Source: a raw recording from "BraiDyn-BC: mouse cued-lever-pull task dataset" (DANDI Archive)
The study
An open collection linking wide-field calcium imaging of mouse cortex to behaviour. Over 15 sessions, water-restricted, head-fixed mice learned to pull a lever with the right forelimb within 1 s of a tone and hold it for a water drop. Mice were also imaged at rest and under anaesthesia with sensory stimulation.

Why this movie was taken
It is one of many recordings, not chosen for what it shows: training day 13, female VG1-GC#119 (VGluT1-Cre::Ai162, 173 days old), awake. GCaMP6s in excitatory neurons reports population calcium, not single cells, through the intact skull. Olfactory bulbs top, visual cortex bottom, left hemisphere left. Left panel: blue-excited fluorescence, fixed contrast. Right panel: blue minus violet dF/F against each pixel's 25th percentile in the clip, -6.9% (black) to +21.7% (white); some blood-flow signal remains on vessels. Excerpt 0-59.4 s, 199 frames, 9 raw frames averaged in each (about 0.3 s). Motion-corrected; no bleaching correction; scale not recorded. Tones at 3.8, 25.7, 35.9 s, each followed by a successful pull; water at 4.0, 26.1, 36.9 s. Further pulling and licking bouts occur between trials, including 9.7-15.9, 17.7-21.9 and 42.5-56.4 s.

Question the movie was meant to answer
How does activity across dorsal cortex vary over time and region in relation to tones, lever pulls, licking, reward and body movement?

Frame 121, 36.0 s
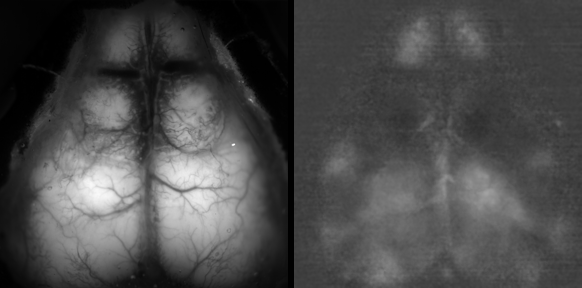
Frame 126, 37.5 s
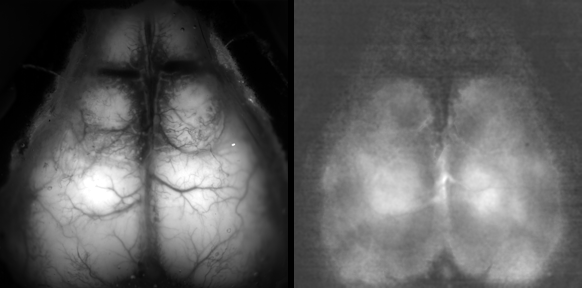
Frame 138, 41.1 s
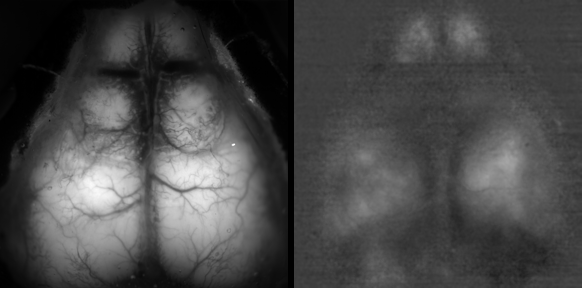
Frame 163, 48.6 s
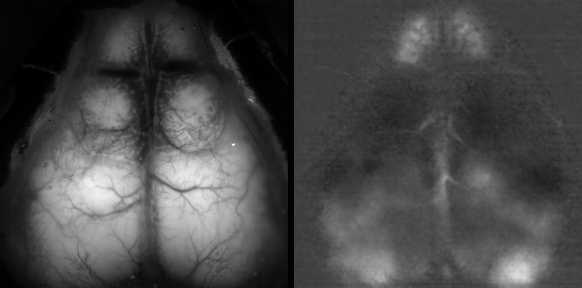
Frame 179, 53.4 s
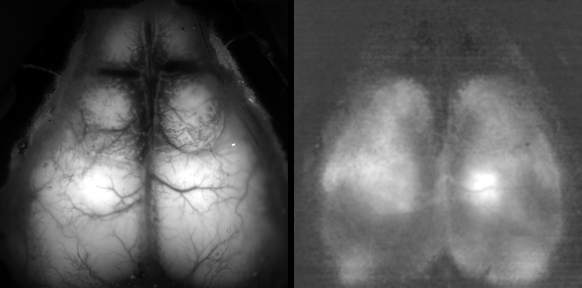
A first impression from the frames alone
A recurring late state links bright olfactory bulbs with posterolateral bands, often about a second after pulling and licking stop. Seen: at 35.4, 47.4 and 57.6 s, and more weakly at 44.1 and 50.7 s, the bulbs are bright while oblique bands run from the limb areas to posterolateral foci. Frontal cortex is weak or weakening. Earlier, at 1.2 and 9.0 s, bright bulbs coincide with a mainly left posterolateral focus. The notes treat bulb lag and posterolateral foci as separate puzzles. Established: sniffing and whisking are often coordinated in rodents. Inference: the mouse may resume coordinated sniffing and whisking after licking, recruiting bulb and barrel cortex together. Against a strict link, at 16.8 s the bulbs are bright without the bands, and at 42.3 s a left posterolateral patch occurs without bright bulbs.

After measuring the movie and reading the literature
Smell bulbs brighten together with side-rear cortex
In five of six one-minute recordings (three of four awake mice), the olfactory bulbs and side-rear cortex brightened together more than brain-wide brightening explains; a fixed link to the end of pulling and licking was clear in only one mouse.

What could not be tested comes first: sniffing, whisking, pupil and exact cortical areas are not available here, so the cause is open. The claimed timing also largely failed. The joint bright state followed 5 of 14 bout ends in this movie, with 4.1 expected by chance, and exceeded chance in 1 of 5 movies with bouts. Bulb signal alone does dip when pulling or licking starts and is raised about a second after it stops (p=0.010).

What is seen is the coupling. At three of the reader's five late frames bulbs and posterolateral cortex are at or above the 91st percentile of the clip while frontal cortex falls; the other two are weaker. Over the whole clip the partial correlation with mean cortex removed is 0.61, and bulb traces from other movies, shifted traces and phase-randomised traces never reach it. It survives removal of fitted bout responses (0.48) and appears in uncorrected blue light. It is present in the first half as well as the second.

It recurs in 4 of 5 other movies, so 5 of 6 in all and 3 of 4 mice, three movies being one animal. The oblique map is clear in mice 119 and 124, where coupling is also present far from bouts in three movies (0.60-0.65, shift p at most 0.011). Mouse 99, which neither pulled nor licked, shows a weak form; mouse 105 shows none, even with the region moved. Removing lagged mean, frontal and limb signals leaves it significant in only 2 of 6 movies. The estimated violet signal has opposite sign, so blood-flow subtraction may add part.

Coordinated sniffing and whisking remains plausible, since the rhythms are known to be linked (PMC9250522). Against its simplest form, my estimated barrel centre is hardly coupled and the link is not tied to bout ends. That position is inferred from landmarks.

The nearest opened paper is the source itself: in one session, bulb, secondary auditory, retrosplenial and visual areas followed pupil dilation after a pull while secondary motor cortex recovered fast. A slow orofacial or arousal component is my best account, at about 50%. What remains beyond that paper is the second-by-second coupling after mean and bout removal in two mice, and retrosplenial cortex on the opposite side once the mean is removed. The archived pupil and face videos across all sessions would decide it; respiration would need measuring.

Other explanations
1. Sniffing and whisking resuming together after licking (first reader), about 30%, possibly the concrete form of the main account. For: OB dips at bout onset and rises after bout end; sniffing and whisking are coupled (PMC9250522, opened; PMC4887653, abstract). Against: the joint post-bout state passes in 1 of 5 movies; coupling also exists far from bouts; my landmark-estimated barrel-centre box is hardly coupled (partial 0.15, 0.15, -0.14, -0.12 in the 119 movies and 124). Not tested: airflow and whiskers.
2. Two regions following one common global or bout response, about 12%. For: mean cortex and bout terms explain 0.43-0.77 of OB variance; strictest control misses p<0.05 in 4 of 6 movies. Against: residual coupling after bout regressors in 4 of 5 movies with bouts. Sufficient in mouse 105.
3. Blood flow or motion, about 8%. For: vessel signals remain; estimated violet partial is negative in 6 of 6 movies and -0.86 at rest, so subtraction could add to the corrected correlation. Against: uncorrected blue still gives 0.50-0.64 in 119 and 124, but only 0.21 in 99.
4. Mean removal forcing opposite signs: may create part of the frontal opposition. Raw OB-PL is 0.55-0.85 and OB-frontal 0.06-0.23 in 119 and 124, so the difference is there without it, though raw OB-frontal is not negative. OB traces from other movies gave 0.38 at most in the main movie, so such geometry alone does not give 0.61.

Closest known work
Nearest, opened: PMC12307678 (the source): OB and AUDs share a pupil-like late course after pulling. It is a trial average of one session and groups RSP and VISp with them. Left as new: moment-to-moment coupling beyond mean cortex and bouts, its oblique map in mice 119 and 124, and retrosplenial cortex on the opposite side.
PMC9250522 (opened, passages): odours alter barrel neurons through whisking and centrally; says barrel activity is modulated by breathing via the olfactory pathway. Differs: two-photon, odours given, no bulb imaging.
PMC5883328 (opened, passages): arousal affects V1 and auditory cortex differently from barrel cortex. Differs: voltage, no bulbs.
PMC11136495 (opened, passages): whisking and walking relations vary over lateral cortex; AUDpo and TEa not above zero in one session, which does not favour a simple whisking account of a posterolateral band. No bulb result in the passages read.
PMC10731520 (opened, passages): whisking-related wide-field signals; bulb boundary used as landmark.
PMC4887653, PMC3403600, PMC3610170: abstracts only: sniff-whisk coordination; barrel gamma locked to a slower rhythm linked to respiration; bulb calcium following sniff timing.

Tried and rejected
Strict post-bout joint state: p=0.051 main; 0.16, 0.24 and 1.0 in 119 day 14, rest and 105; 0.010 in 124. Late-only emergence: rejected. Matched left-right asymmetry of OB and PL: r -0.35, 0.15, 0.13, -0.37, 0.03, 0.00, no sign of a lateralised drive. Fixed order: broad peak at lag 0 to +0.3 s in 119, +0.6 to +0.9 s in 124, PL leading by 0.6 s in 99. Wrong box in 105: moving it gave 0.10-0.27 only, and the far-from-bout value there was 0.34, p=0.24. PL is not always the peak: rank among cortical pixels 99, 93, 95, 99, 66 and 94%, and in 119 day 14 and rest the best left pixel lies more medially at (72,212). Main movie far from bouts: only 20 frames, not tested. Many tests were run without correction for multiple testing; shift tests have a floor near 1/180. The post-bout p=0.010 for 124 should be read so.
RAW-DATA PROCESSING: 9-frame averaging (0.3 s) hides sniff and whisk cycles and limits lag precision, and cannot by itself link two distant regions; the per-pixel percentile baseline only offsets traces; wide-field light mixes depths, but scatter cannot join bulbs to posterior cortex across uncoupled frontal cortex. Violet subtraction could add some coupling. One-minute excerpts could over- or under-state it: the correlations describe these minutes, not sessions.

